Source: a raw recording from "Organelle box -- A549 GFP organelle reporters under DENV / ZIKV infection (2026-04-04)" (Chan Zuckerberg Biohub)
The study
Live human A549 lung adenocarcinoma cells, each well carrying one GFP-tagged organelle marker, were imaged in 3D every 6 h on a spinning-disk confocal. For this marker there was one well each of uninfected, Dengue-infected and Zika-infected cells.

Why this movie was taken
It is one of 9 fields from the Dengue well (A5), in a collection made to follow organelles and cell appearance over infection; nobody picked it for what it shows. Left: GFP-tagged PNPLA2, listed as a lipid droplet marker, as a maximum projection that may not span the whole cell depth, gamma 0.7, fixed contrast; the brightest parts can saturate. Right: label-free phase of the same field, one plane, reconstructed from brightfield. 0.352 µm per pixel. Five frames, at 0, 6, 12, 18 and 24 h after the first; filming began a few hours after virus was added, dose not given. No channel reports which cells are infected. Cells can move, divide or detach unseen between frames. Bleaching, drift and focus are uncorrected. Fields of one well may overlap and are not independent replicates.

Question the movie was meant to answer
Do the PNPLA2-GFP signal and the shape, number or texture of the cells change over 24 h in a Dengue-exposed well, and if so when and in which cells?

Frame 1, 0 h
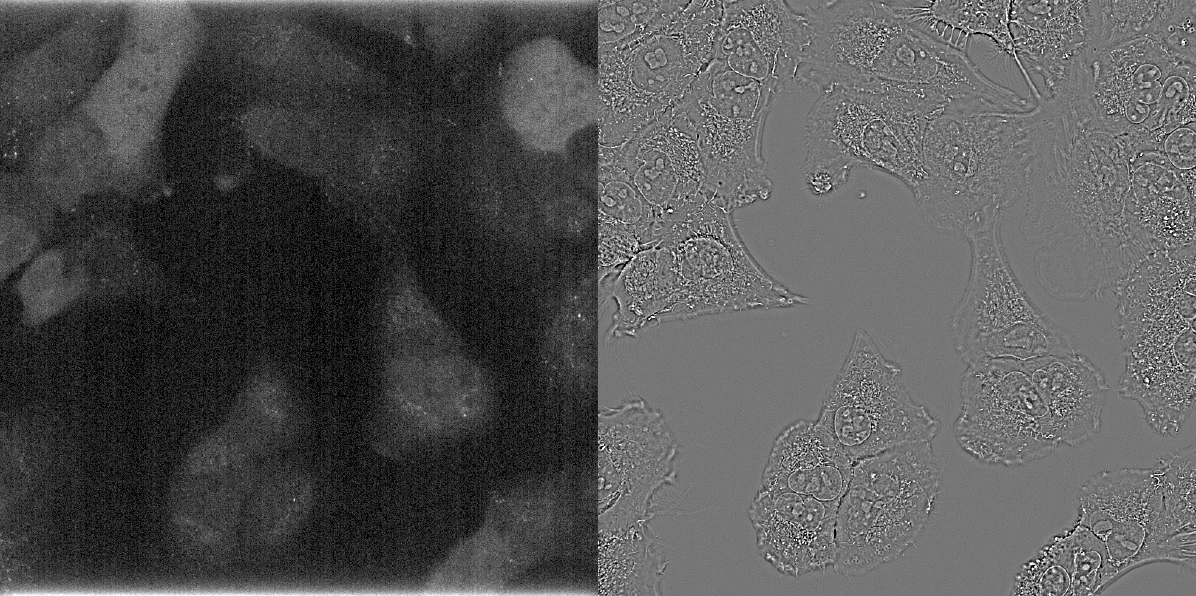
These A549 lung epithelial cells carry GFP on PNPLA2 (ATGL), the lipase that takes the first fatty acid off stored triglyceride. In other cells it moves between the ER, cytosol and lipid droplet surface, where ABHD5 activates it and G0S2 restrains it, so its location bears on how droplet fat is released for membranes and β-oxidation. Dengue replicates on remodelled ER, and other studies report that its capsid binds droplets [PMC2760139] and that infection promotes lipophagy [PMC3185800]. The movie can therefore test whether the lipase pool or the cells change as infection may proceed, although nothing here marks infected cells.

At this point, a few hours after virus was added, most cells hold PNPLA2 as a weak, diffuse pool with a few small puncta, probably lipase on droplets, though other compartments are possible. Expression varies: two patches in the upper islands are much brighter, and each covers two nuclei, so they are probably pairs of neighbouring or sister cells. Their signal fills cytoplasm and nucleus alike and dips only over the nucleoli, so strong expressers carry mainly a soluble pool with little visible on droplets.

The cells look healthy, spread in islands around bare substrate, with clear nuclei, nucleoli and granular cytoplasm. Retraction fibres and a small blebbed knob at one cell's edge suggest ordinary motility. No widespread rounding or other cytopathic effect is visible, so this serves as an early reference rather than an uninfected baseline.

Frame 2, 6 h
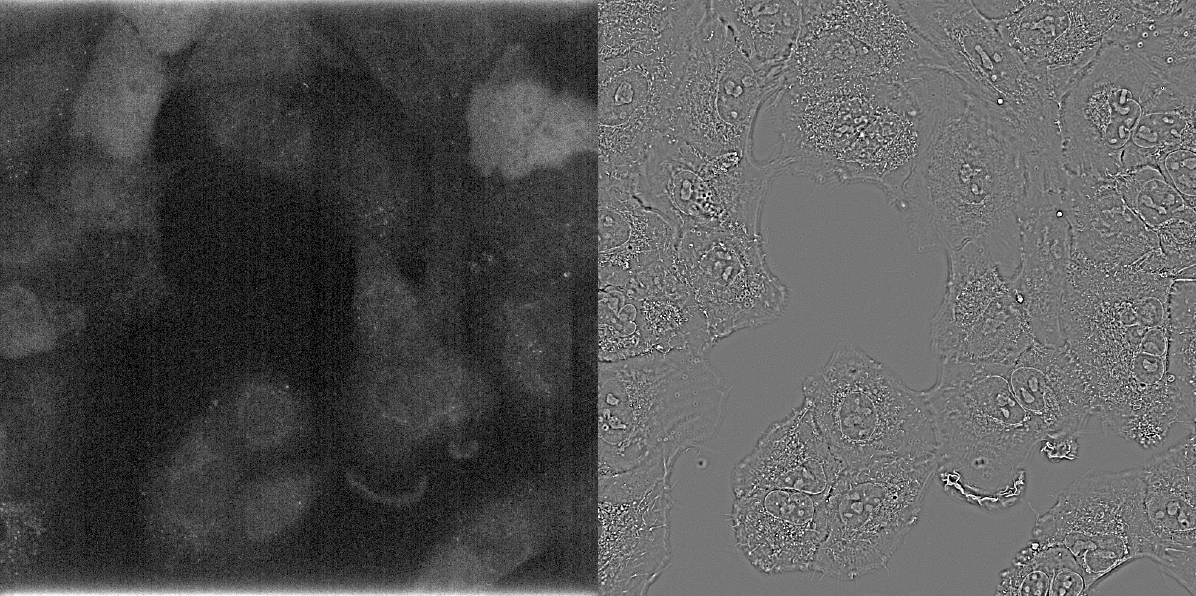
The cells are mainly spreading and migrating, closing the bare substrate between islands, which falls from about 31% to 18% of the field. The lower part of the left island has moved into the gap while its pointed tip has drawn back, and the lower cluster now touches its right-hand neighbours through a thin lamella. Near that junction, one cell has a thick, folded crescent at its free edge, probably an actin-driven ruffle. PNPLA2-GFP outlines it faintly, more likely because folded cytoplasm is thicker there than because lipase is recruited. Uninfected cells in this experiment carry similar crescents, so it is no sign of infection.

PNPLA2 itself shows no clear redistribution: most cells keep the weak diffuse pool with sparse puncta. Both bright patches now resolve into two neighbours. In the upper left, a dark seam separates the bright cell from a second one above it; the lower cell is slightly dimmer, which spreading, bleaching or focus could explain. In the upper right, a seam divides two cells of unequal brightness, each with its own nucleus.

One left-island cell now has coarse dark vesicles over or beside its nucleus, and an upper cell has dense granules gathered centrally within a wide, thin lamella. These could be droplets, lysosomes or vacuoles; neither feature identifies infection. Most nuclei look intact, with no widespread cytopathic effect.

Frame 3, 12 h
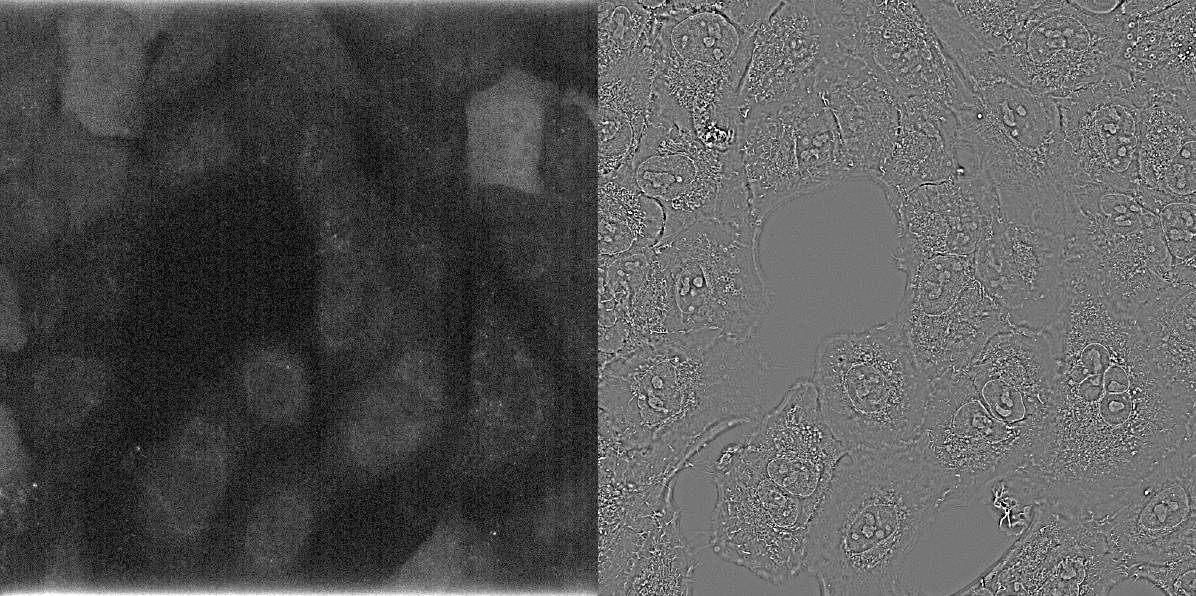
The epithelium is still closing its central gap: cells on the right advance into it as a compact group, by up to about 20 µm, while the upper-left margin holds still and cells at the lower left and below spread towards each other. This is sustained motility, with actin-driven spreading probably doing the work. The ruffled crescent is gone, as expected of a transient fold, though the tangled material now nearby could be its remnant.

PNPLA2 shows no convincing redistribution. The weak pool is strongest over the thick cell centres and sparse puncta persist, so no clear shift onto droplets is visible. The bright upper-right pair has separated: one is now a sharp-edged polygonal cell with a single large nucleus, and the other is probably the bright sliver at the field edge.

Several smaller cells occupy the place of the broad granular cell at the top, through either division or rearrangement. The left-island cell that held coarse vesicles, if it is the one still in that place, now has a clear nucleus without them, so they were probably transient. Just above it, the bright upper-left cell ends in a granular tail with a compact, blebbed knob, perhaps a retracting edge or debris. One large cell on the right has several clustered nuclei. A549 cells can become multinucleate without infection. No widespread cytopathic effect is evident.

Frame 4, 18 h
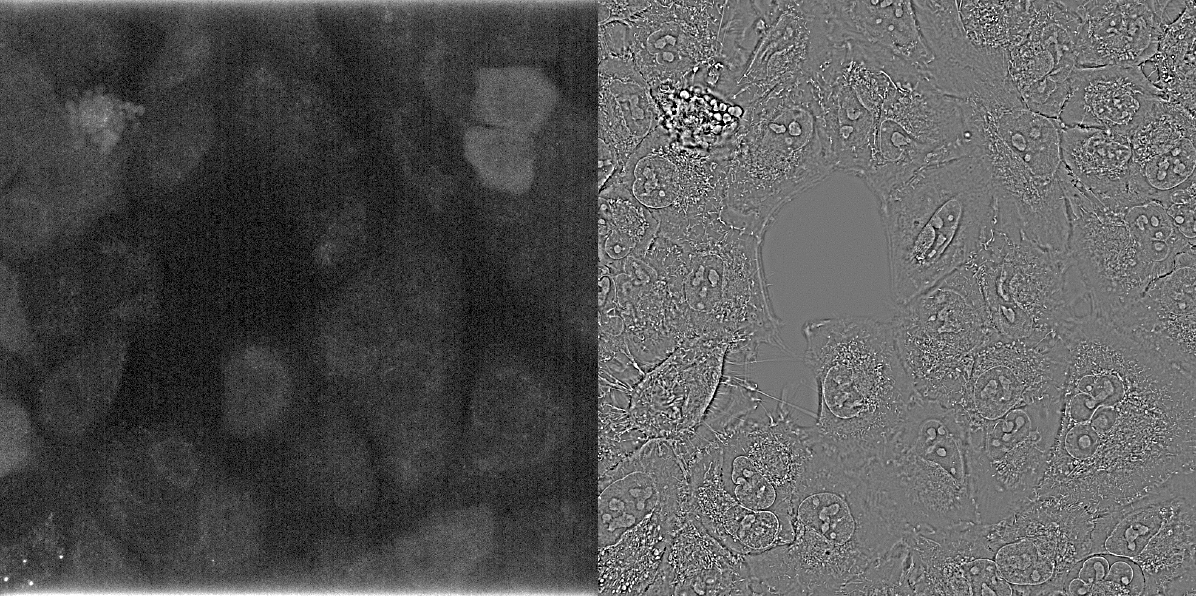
One cell is now dying while the surrounding epithelium stays viable. In the upper left, a compact mass of rounded blebs, resembling apoptosis, sits where the bright cell's blebbed tail lay at 12 h. The blebs contain PNPLA2-GFP and that cell's bright, sharp-edged outline is gone, so it is probably the one that collapsed. The knob may have been early damage or only debris. An intact nucleus still lies just below the corpse, where the briefly vesiculated cell was. One death could reflect Dengue or ordinary turnover.

The upper-right bright cell has probably divided: two similarly bright cells now share its footprint, separated by a cleft. Each has one smaller nucleus in place of the single large one, and together they keep nearly the same area (about 870 and 920 µm²) and total PNPLA2-GFP, as expected if one cell's contents were shared out. Mitosis itself went unseen.

Elsewhere cells keep closing the gaps. The lower openings have mostly filled, while one lower-left cell has pulled back, leaving retraction fibres. PNPLA2 stays mainly diffuse. Puncta are fainter in the multinucleate cell but bright in the lower-left corner, so there is no consistent shift onto droplets; focus may contribute.

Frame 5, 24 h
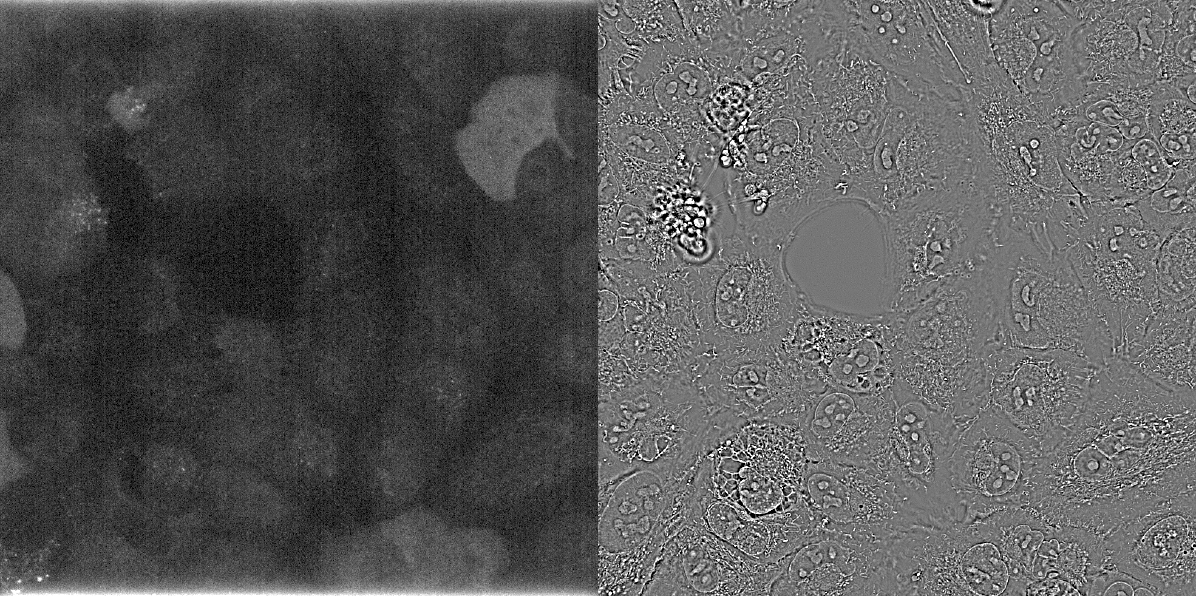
Cell damage is now more widespread, although most of the epithelium remains viable. In the upper left the single blebbed mass has given way to two compact granular masses with fragments between them. A second death is more likely than breakage alone, because the dense material covers nearly twice the area and the intact nucleus that lay below the first corpse can no longer be found. PNPLA2-GFP forms clustered puncta in both masses, which may be lipase on condensed droplets or autofluorescent debris.

Two other cells, one bordering the gap and one below and to its left, now carry coarse vacuoles around intact nuclei; cells in those places had none at 18 h. PNPLA2-GFP is excluded from the largest vacuoles and does not ring them, which argues against lipase-coated droplets. Swollen ER or endolysosomes are likelier, and engulfed debris is possible. Zika makes cells vacuolate in other work [PMC7508361], and Dengue triggers an ER stress response in A549 cells [PMC2045667]. Similar vacuolated cells appear at 24 h in two other fields of this well but in none of three uninfected fields, so a Dengue effect is plausible, though nothing here identifies infection.

Neighbours have narrowed the central gap to a smooth, nearly round hole about 35 µm across and closed the smaller one beside it. The upper-right bright pair has lost its cleft and curves around a dimmer neighbour, but two nuclei remain inside the bright area, so the daughters have probably pressed together. Across 24 h, PNPLA2 shows no field-wide shift onto droplets.

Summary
PNPLA2 (ATGL) starts triglyceride breakdown on lipid droplets, releasing fatty acids for membranes and β-oxidation. In other work, Dengue uses remodelled ER and promotes lipophagy, so lipase location and cell damage are both relevant. At 0 h, A549 cells formed islands with a weak, diffuse PNPLA2-GFP pool, sparse puncta probably on droplets, and a few much brighter cells whose signal filled cytoplasm and nucleus but not nucleoli. Cells then spread and migrated, probably by actin-driven protrusion, and bare substrate fell from about 31% of the field at 0 h to 9% at 12 h and 2% at 24 h. One cell carried a transient ruffle-like fold at 6 h. By 18 h one bright cell had probably divided, while an upper-left cell, probably another bright one, had collapsed into blebs resembling apoptosis. At 24 h, two granular masses lay there, suggesting a second death, and two other cells had become coarsely vacuolated around intact nuclei. The central gap had narrowed to a round hole. Most cells remained spread and looked viable throughout, and their PNPLA2 stayed mainly diffuse.

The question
The movie answers this partly. PNPLA2-GFP shows no field-wide redistribution onto droplets from 0 to 24 h. Detectable puncta thin out from about 30 to 17 per 10,000 µm² of cell area, but they thin out similarly in three uninfected fields, so this follows crowding, bleaching or focus rather than Dengue. The clearest local change is in the blebbed mass at 18 h and the granular masses at 24 h. Cells became more spread and crowded from 6 h onward, as uninfected cells also did. Damage was local: blebbing at 18 h, then two masses and two vacuolated cells at 24 h. The coarse vacuolation is the change that best separates the wells: it appears at 24 h in all three Dengue fields examined and in none of the three uninfected ones. That makes a Dengue effect plausible but not shown, because no marker identifies infected cells, there is one well per condition, and few cells are affected. Death alone does not separate them, since a blebbed, corpse-like ball also occurs in an uninfected field.

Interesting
First, coarse vacuoles fill two cells near the gap at 24 h, having formed within 6 h. PNPLA2-GFP is excluded from the largest, so they are probably not lipase-coated droplets; swollen ER, endolysosomes or engulfed corpse fragments remain. The vacuolation is clear, its cause uncertain. ER-lumen, LAMP1 and neutral-lipid labels with Dengue NS3 or dsRNA staining, and frequent imaging, would separate these.

Second, PNPLA2 puncta recur in the lower-left corner from 0 to 24 h, with a few much brighter from 12 h, while most cells stay diffuse. A droplet-rich cell or lineage could persist there, but I am only moderately sure, because cell identity is untracked and the region lies at the frame edge. Tracking with a neutral-lipid dye, then ATGL inhibition, would test it.

Third, the central gap becomes smooth and nearly round by 24 h, about 35 µm across. Its margin may have shifted from crawling towards a contractile actomyosin cable, which rounds and smooths gaps in other epithelia [PMC4510701]. Uninfected gaps also round up, so infection is not needed. The rounding is clear, the mechanism a guess. Live F-actin and myosin imaging, with rim ablation, would test it.

